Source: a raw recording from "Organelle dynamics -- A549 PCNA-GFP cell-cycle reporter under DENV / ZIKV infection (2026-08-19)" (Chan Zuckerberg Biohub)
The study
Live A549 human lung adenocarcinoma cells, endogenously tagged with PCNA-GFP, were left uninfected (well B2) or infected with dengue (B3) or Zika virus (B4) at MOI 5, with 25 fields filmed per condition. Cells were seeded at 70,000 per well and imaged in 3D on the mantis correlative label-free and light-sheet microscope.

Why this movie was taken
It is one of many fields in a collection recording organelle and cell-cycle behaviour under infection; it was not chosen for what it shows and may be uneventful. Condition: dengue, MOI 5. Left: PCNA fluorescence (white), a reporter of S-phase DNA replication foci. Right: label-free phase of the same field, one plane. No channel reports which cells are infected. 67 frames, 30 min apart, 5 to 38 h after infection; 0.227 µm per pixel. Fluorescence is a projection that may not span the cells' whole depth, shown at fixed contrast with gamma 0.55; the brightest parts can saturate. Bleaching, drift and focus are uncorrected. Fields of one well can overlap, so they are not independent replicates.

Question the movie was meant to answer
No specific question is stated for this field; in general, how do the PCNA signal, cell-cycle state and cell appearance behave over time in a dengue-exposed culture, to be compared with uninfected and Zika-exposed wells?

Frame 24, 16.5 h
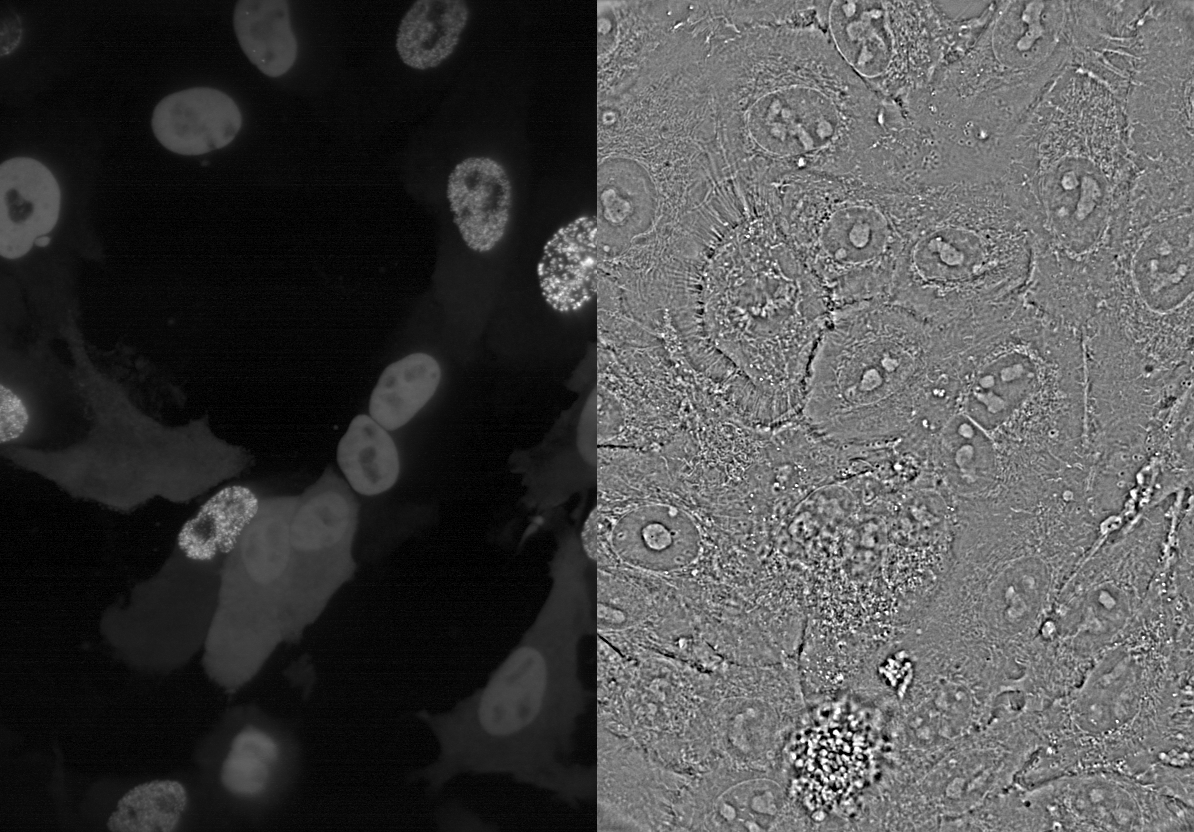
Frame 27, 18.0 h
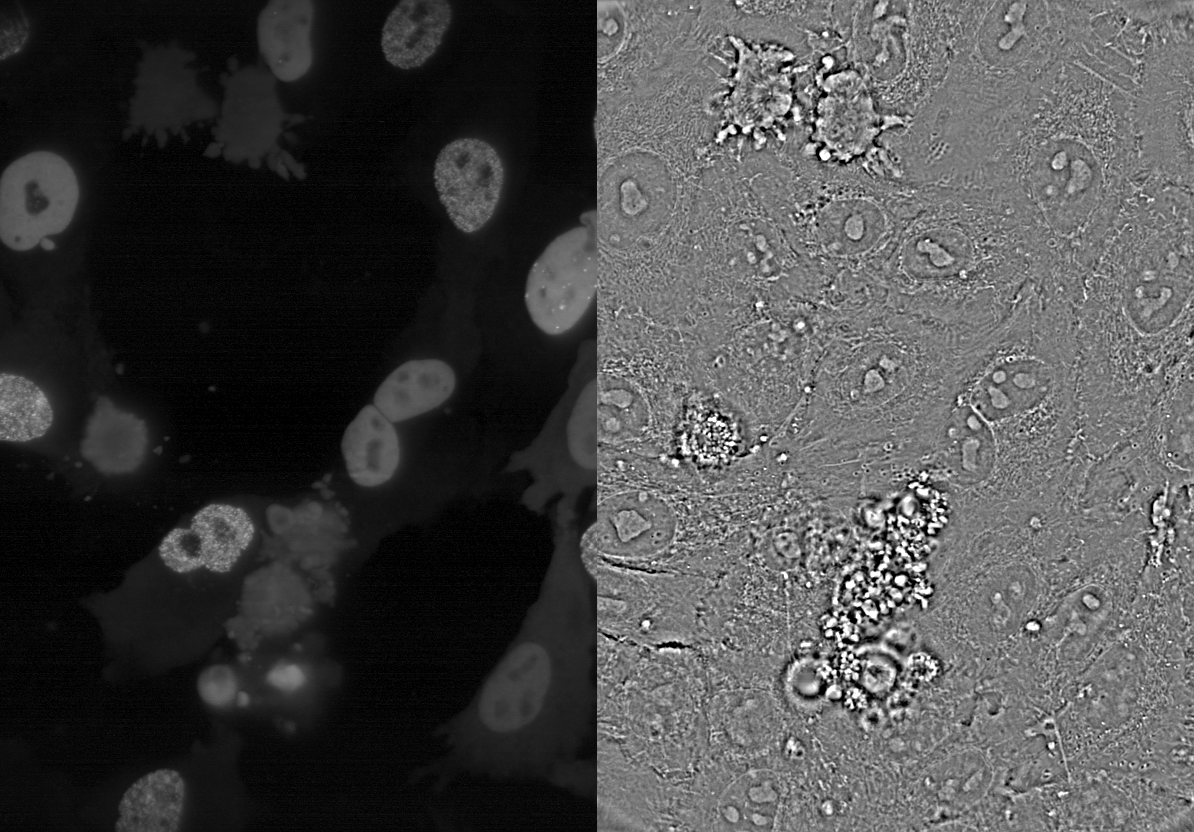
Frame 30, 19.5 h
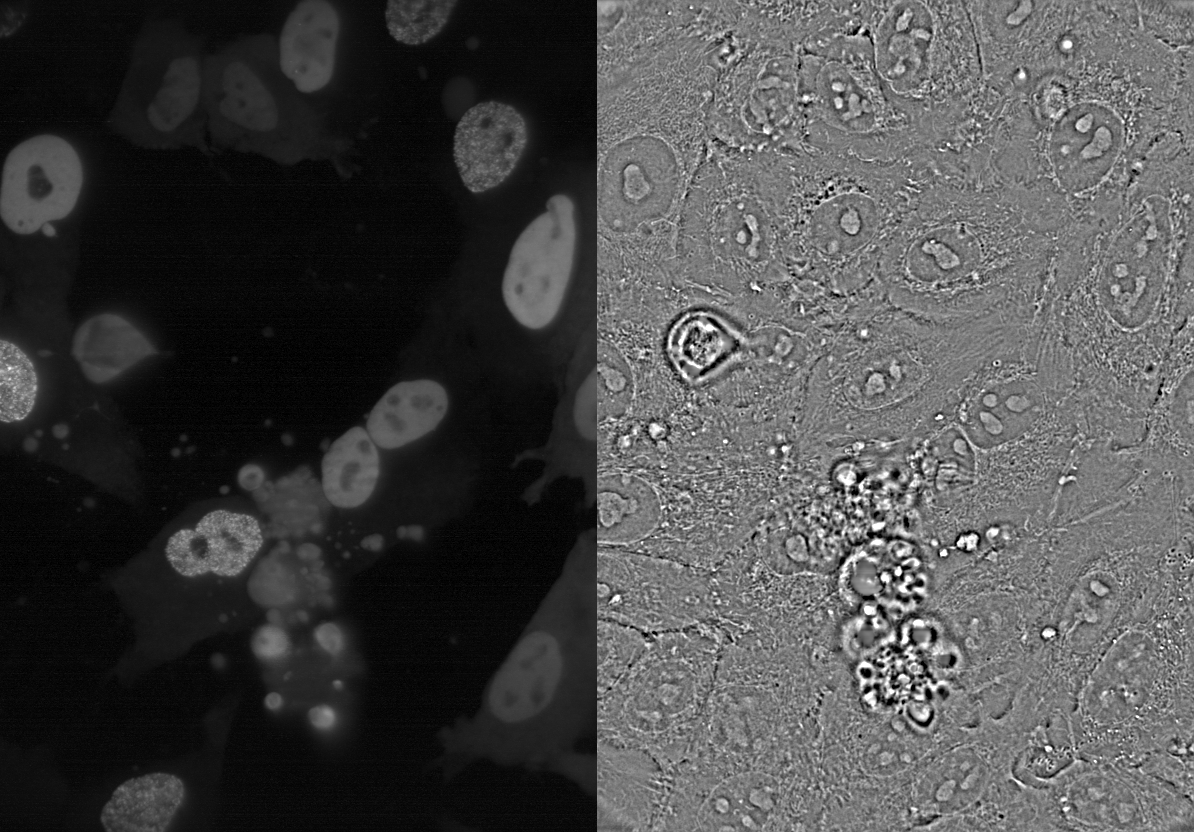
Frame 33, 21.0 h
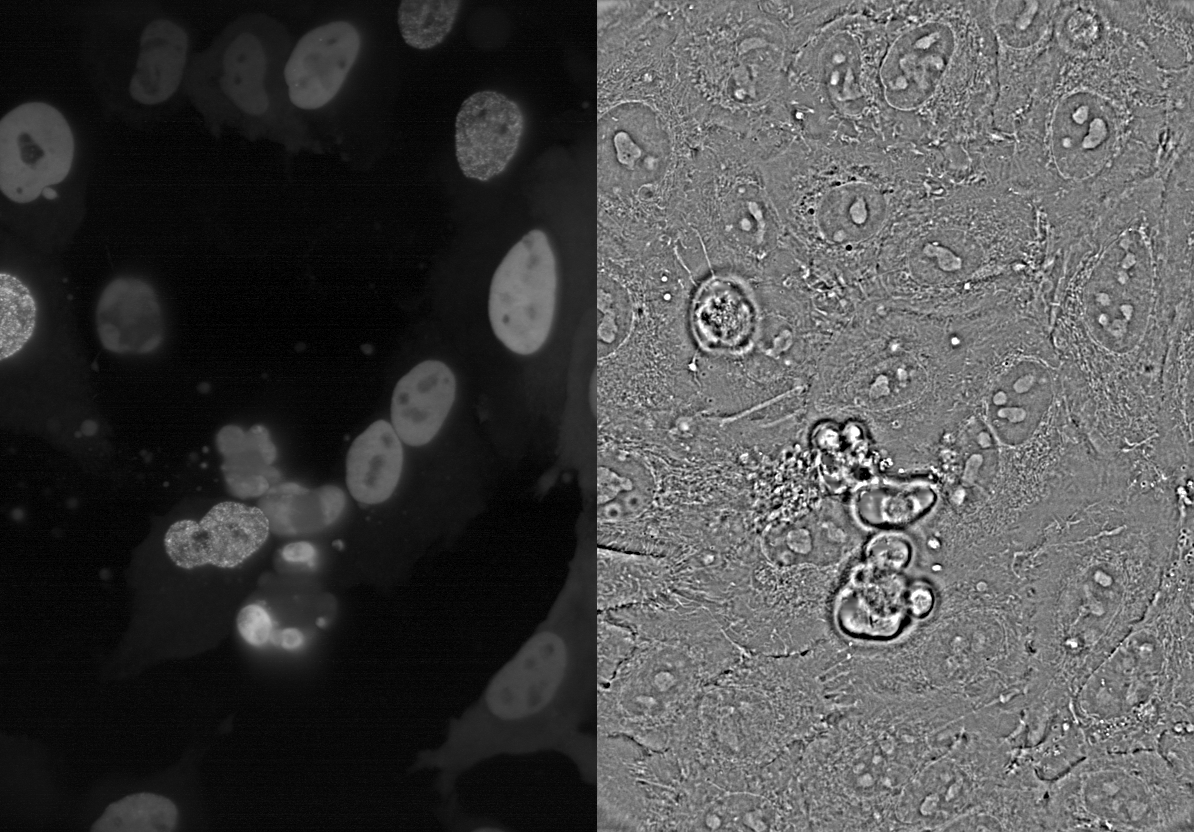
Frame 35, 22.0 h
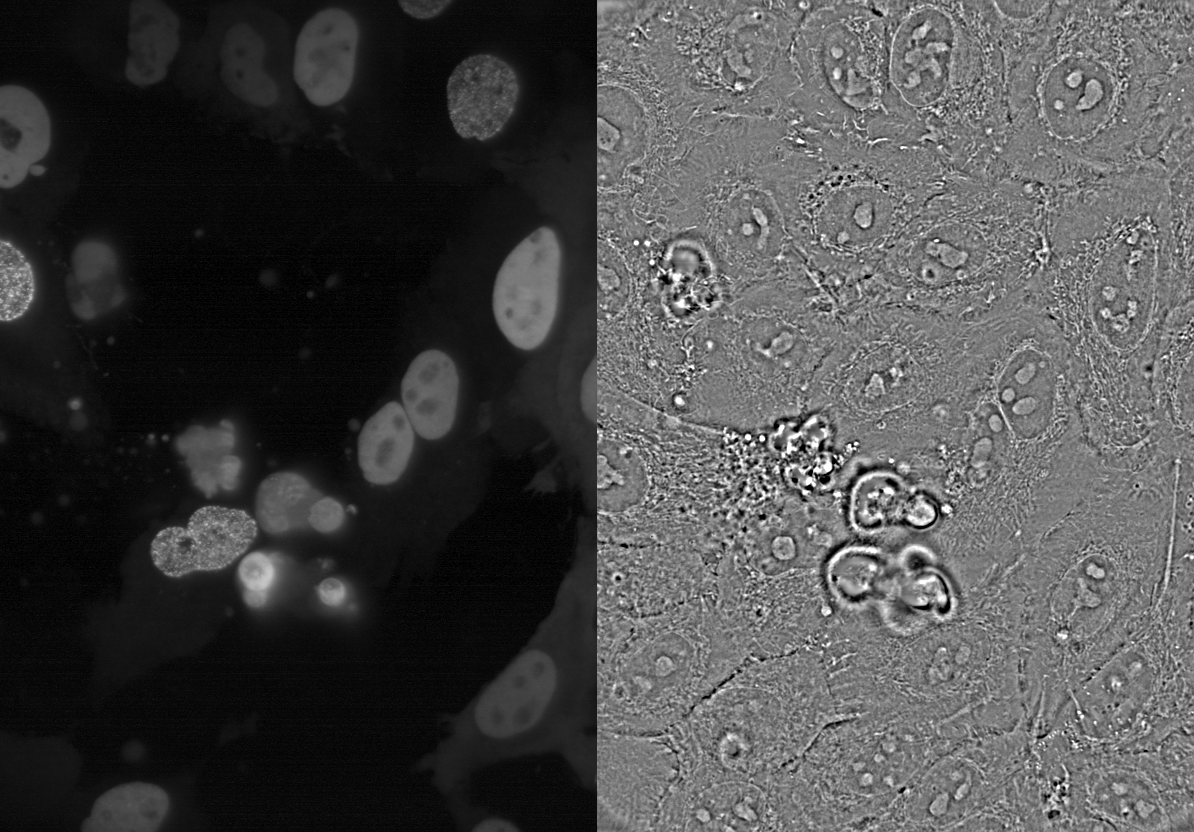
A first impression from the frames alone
Fate after S phase changes near 14 h: most earlier S exits lead to mitosis, none of the later ones do. Seen in frames: three of the four nuclei that lost S-phase foci by 13.5 h divided after a G2 of about 2-4 h; the lowest large nucleus did not, and died. Nuclei that lost their foci from about 14.5 h on (upper edge 14.5 h, right edge 18 h, lower edge 20 h, then the left-edge nucleus and the two sisters at about 23.5-27 h) are never seen to divide. They die, or stay diffuse for up to almost 24 h. DNA synthesis can still start and end after the point where mitotic entry stops, so the block looks like G2/M and not a general shutdown. Inference: a time-dependent block, possibly virus-related, falls between S exit and mitotic entry. The late nuclei are few and some are cut by the field border.

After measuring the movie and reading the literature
No general 14-hour division block under dengue
In this field none of six glowing cells that lost their DNA-copying spots from 14 hours on was seen to divide, but in two other fields of the same dengue-exposed well 10 of 13 late finishers entered division, so the field does not show a general block at 14 hours.

The tests that would establish a virus-caused block, an infection marker and stains for mitotic regulators, cannot be run on this record. The test that can be run, whether late S exits divide in other fields of the same well, came out against the claim.

As a description of the main field the first reader is largely right. Three of four early nuclei divided, at 8, 10-10.5 and 17.5 h; the fourth died undivided. None of six nuclei losing foci from 14 h on was seen to divide.

The six are not one kind. PCNA foci normally grow to a maximum at the end of S, the published rule for calling S/G2 (PMC5464964). Two late nuclei did so (scores 0.44 and 0.33). Four faded from fine foci (0.16-0.22), one after regaining foci, two cut by the border. About 20 uninfected exits scored 0.28-0.51, but a dengue nucleus that then entered mitosis scored 0.24, so the score is not decisive. "Completed S, then blocked" rests on two cells here; 3/4 against 0/2 gives p=0.40.

In two other dengue fields, 10 of 13 informative late-S exits from 14 h on entered mitosis (9 of 12 without the ambiguous k153), after exits as late as 22 h and with mitosis as late as 29 h. Entry was scored; separation into two daughters is clear in at least four. PCNA-dark cells in the main field divide at 29-29.5, 33 and 37-37.5 h. Uninfected late exits divided in 8 of 8 informative cases.

Some results lean the other way. Over three dengue fields 5 of 15 informative late-S exits failed: two stayed diffuse, for 24 h and at least 14 h, and three died. At or after 19 h only four of seven entered mitosis, and no dengue exit after about 22 h could be followed long enough. A lower division rate, or a later stop, is therefore not excluded. Failure also occurs before 14 h, in one main-field nucleus and in other2 k85, which argues against a switch at that time. Infection as cause is untested: one well per condition, no marker.

The projection cannot create nuclear breakdown followed by two daughters, and 30-min frames with long follow-up make missed divisions of k51 or k136 unlikely. It could hide late foci lying outside its depth, and border cropping, gamma and saturation alter the score; the fades may partly come from this. The stills led to pooling of different foci losses.

The record has no paper, and searches found no live PCNA study of dengue and G2 fate. Verdict: a small-sample pattern strengthened by pooling.

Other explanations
1. Culture-wide G2/M stop at 14 h. For: 0/6 here. Against: 10/13 elsewhere in the well. About 0.05.

2. Cell-by-cell arrest or death after S in a minority. For: 5/15 dengue late exits fail; 8/8 informative uninfected late exits divide. Against: small counts, one well each, no infection marker, several uninfected late exits censored. About 0.5 as a contributor; a viral cause is untested.

3. Misclassified exits. For: 4 of 6 late main nuclei show no late-S maximum. Against: k153 shows that a real late-S nucleus can score 0.24, and k97 is mostly out of view, so a late phase may be missed. About 0.7.

4. Gradual decline, or a later stop after about 22 h. Neither shown nor excluded. About 0.25.

5. Phototoxicity of PCNA-bright cells. Against: uninfected PCNA cells on the same schedule divide to about 38 h. Alone about 0.05; a virus-light interaction is untested.

6. Censoring and borders. k97 and k57 are cut; k38 is followed 8.5 h, equal to the longest uninfected interval.

7. Ordinary long G2. Uninfected k13 took 8.5 h and k29 7.5 h; cannot explain 24 h.

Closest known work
PMC5464964 (opened) is nearest: endogenous PCNA reporter; foci grow to a maximum intensity spread at the end of S, used to call S/G2, and mitosis is a drop in nuclear PCNA. Same readout and rule; no virus. Left as new: nothing firm, only the untested fades.
PMC9640912 (opened): live dengue protease reporter, onset about 8 h, half-maximum about 14 h on average. Same virus and time-lapse design; different system, and the passages read gave no cell-cycle result.
PMC2909154 (not opened; abstract opening): HIV-1 Vpr G2/M arrest initiated in S. Related logic, other virus.
PMC9606669 (not opened; abstract opening): states that Zika induces double-strand breaks in neural progenitors. Not dengue or PCNA.
PMC5418196, PMC6156224 (not opened): cell-cycle exit from G2 after DNA damage; no virus.
Searches 24, 26, 32, 33, 35 and 36 returned no live PCNA study of dengue and G2 fate; weak evidence of absence.

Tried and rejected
Automated exit calls alone: rejected, since they include dying nuclei (main k89), swaps (other7 k39, other2 k122), dim dead cells and nuclei whose foci return (other5 k41, k47). Cases used were read in strips. Duplicates were merged (other2 k19/k130, k42/k157; other7 k35/k100 probably one nucleus).
A score threshold of 0.28 as proof of late S: weakened by k153.
Fate was read by one unblinded reader. In other2 and other5 only exits from f10 on were put in strips. other5 k115 left view and k24 was censored; both excluded.
Bleaching and repeated frames: a check, not the cause.
Long S phase as a sign of abnormality: dropped, uninfected nuclei also stay in S 13 h or more.
Cytoplasmic PCNA persisting in daughters (other2): not pursued; an uninfected field also shows slow return late.
NOT RUN: lineage analysis of all 75 fields; staining for infection, cyclin B1, phospho-CDK1, phospho-H3 or DNA damage (not possible from this record).

